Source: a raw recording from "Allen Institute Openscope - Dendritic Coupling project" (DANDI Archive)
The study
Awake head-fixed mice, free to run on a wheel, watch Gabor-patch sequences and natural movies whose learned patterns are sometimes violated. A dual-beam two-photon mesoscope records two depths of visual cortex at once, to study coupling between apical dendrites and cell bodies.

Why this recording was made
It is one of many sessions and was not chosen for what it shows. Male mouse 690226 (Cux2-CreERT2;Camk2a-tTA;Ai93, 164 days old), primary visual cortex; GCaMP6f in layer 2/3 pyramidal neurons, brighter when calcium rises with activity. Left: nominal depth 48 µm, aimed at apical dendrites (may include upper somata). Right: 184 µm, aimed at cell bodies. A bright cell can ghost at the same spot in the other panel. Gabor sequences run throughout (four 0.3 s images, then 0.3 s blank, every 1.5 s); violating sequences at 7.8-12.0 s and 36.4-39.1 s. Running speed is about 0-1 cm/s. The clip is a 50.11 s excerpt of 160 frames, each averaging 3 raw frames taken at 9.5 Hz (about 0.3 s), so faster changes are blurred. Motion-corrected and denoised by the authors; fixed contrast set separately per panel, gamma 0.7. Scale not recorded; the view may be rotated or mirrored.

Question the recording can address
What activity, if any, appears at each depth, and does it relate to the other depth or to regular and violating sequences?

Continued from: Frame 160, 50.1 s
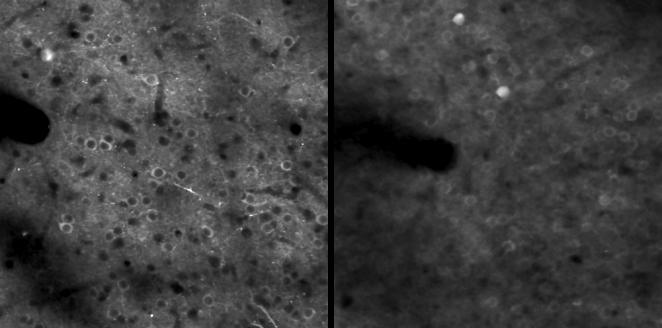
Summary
Layer 2/3 pyramidal neurons combine visual drive with long-range input to their apical tufts. Spikes and strong dendritic depolarization admit calcium, which GCaMP6f reports; most isolated single spikes go undetected in such population imaging [PMC8060029]. Here, activity was sparse and passed between neurons in brief transients, but small groups switched on together more often than chance, most clearly at 5.4 s, when about a tenth of active sites at each depth rose in one frame.

The upper-right shallow neuron burst repeatedly (0.9-5, 8.2-8.8, 10.4, 14.5, 18.0 and 23.3-25.8 s, then near 30, 33-34 and 39 s). Calcium filled its soma and proximal dendrites, fitting back-propagating spikes, and usually left the dendrites first. A bottom-edge shallow neuron rose with it at 2.5, 18.0, 23.3-24.0, 30, 33 and 39 s, but fired without it at 47.9 s.

Deep somata flared in changing sets, for example at 8.5, 15.4 and 27.4 s. Shallow dendrite-like segments also lit without visible active somata, notably at 2.2, 10.7-11.0, 33.7 and 49.8-50.1 s.

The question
Partly answered. Both depths clearly show sparse activity: shallow somata, dendrites and probable axonal puncta (8.5, 27.4, 50.1 s), and deep somata (8.5, 15.4, 27.4 s). Within the shallow plane, soma and proximal dendrites are clearly active together at 8.5 s. New transients at the two depths tended to start in the same frames (r about 0.55), though faint ghosting adds to this.

Coupling of a particular deep soma to a shallow tuft is not shown. The top deep cell and the curved shallow process rose together at 10.7 s, but outside that event their signals were uncorrelated (r about 0), and no trunk was traced.

Deep transients started about half as often in the first 0.3 s of each 1.5 s sequence as later in it, so the deep population weakly followed the regular sequences; the shallow plane showed only a hint of this. Neither violating period (7.8-12.0, 36.4-39.1 s) produced a population surge: new transients were slightly more frequent, but no more than shifted time windows gave. The same count did jump when Gabors replaced a blank screen in another session of this mouse. Two violations cannot exclude small or cell-specific responses.

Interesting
1. The upper-right and bottom-edge shallow neurons were co-active at least six times, more than time-shifted data predict (r 0.49). They probably share input or arousal state (moderate confidence; the pair was picked after viewing), but the upper-right cell's solo bursts and the bottom cell's at 47.9 s show the link is not obligatory. Full-session correlations with running and pupil size as covariates would test this.

2. The curved process, vertical segment and pieces beside the central vessel lit together at least eight times, including 2.2, 7.6, 11.0, 14.2, 17.3, 30.9 and 33.7 s. They are very probably branches of one neuron (r about 0.9), but whether local events or back-propagating spikes drive them is unknown. A structural z-stack to trace the parent, then faster soma-dendrite imaging, would decide.

3. The top deep neuron stays bright, with no dark nucleus, yet its dendrite brightens and dims (10.7, 13.9, 15.1, 27.7 s). It is probably active with heavy GCaMP expression (moderate confidence), so its calcium handling may be abnormal. Unsaturated imaging over days and post-hoc staining for nuclear GCaMP and cell health could test this.

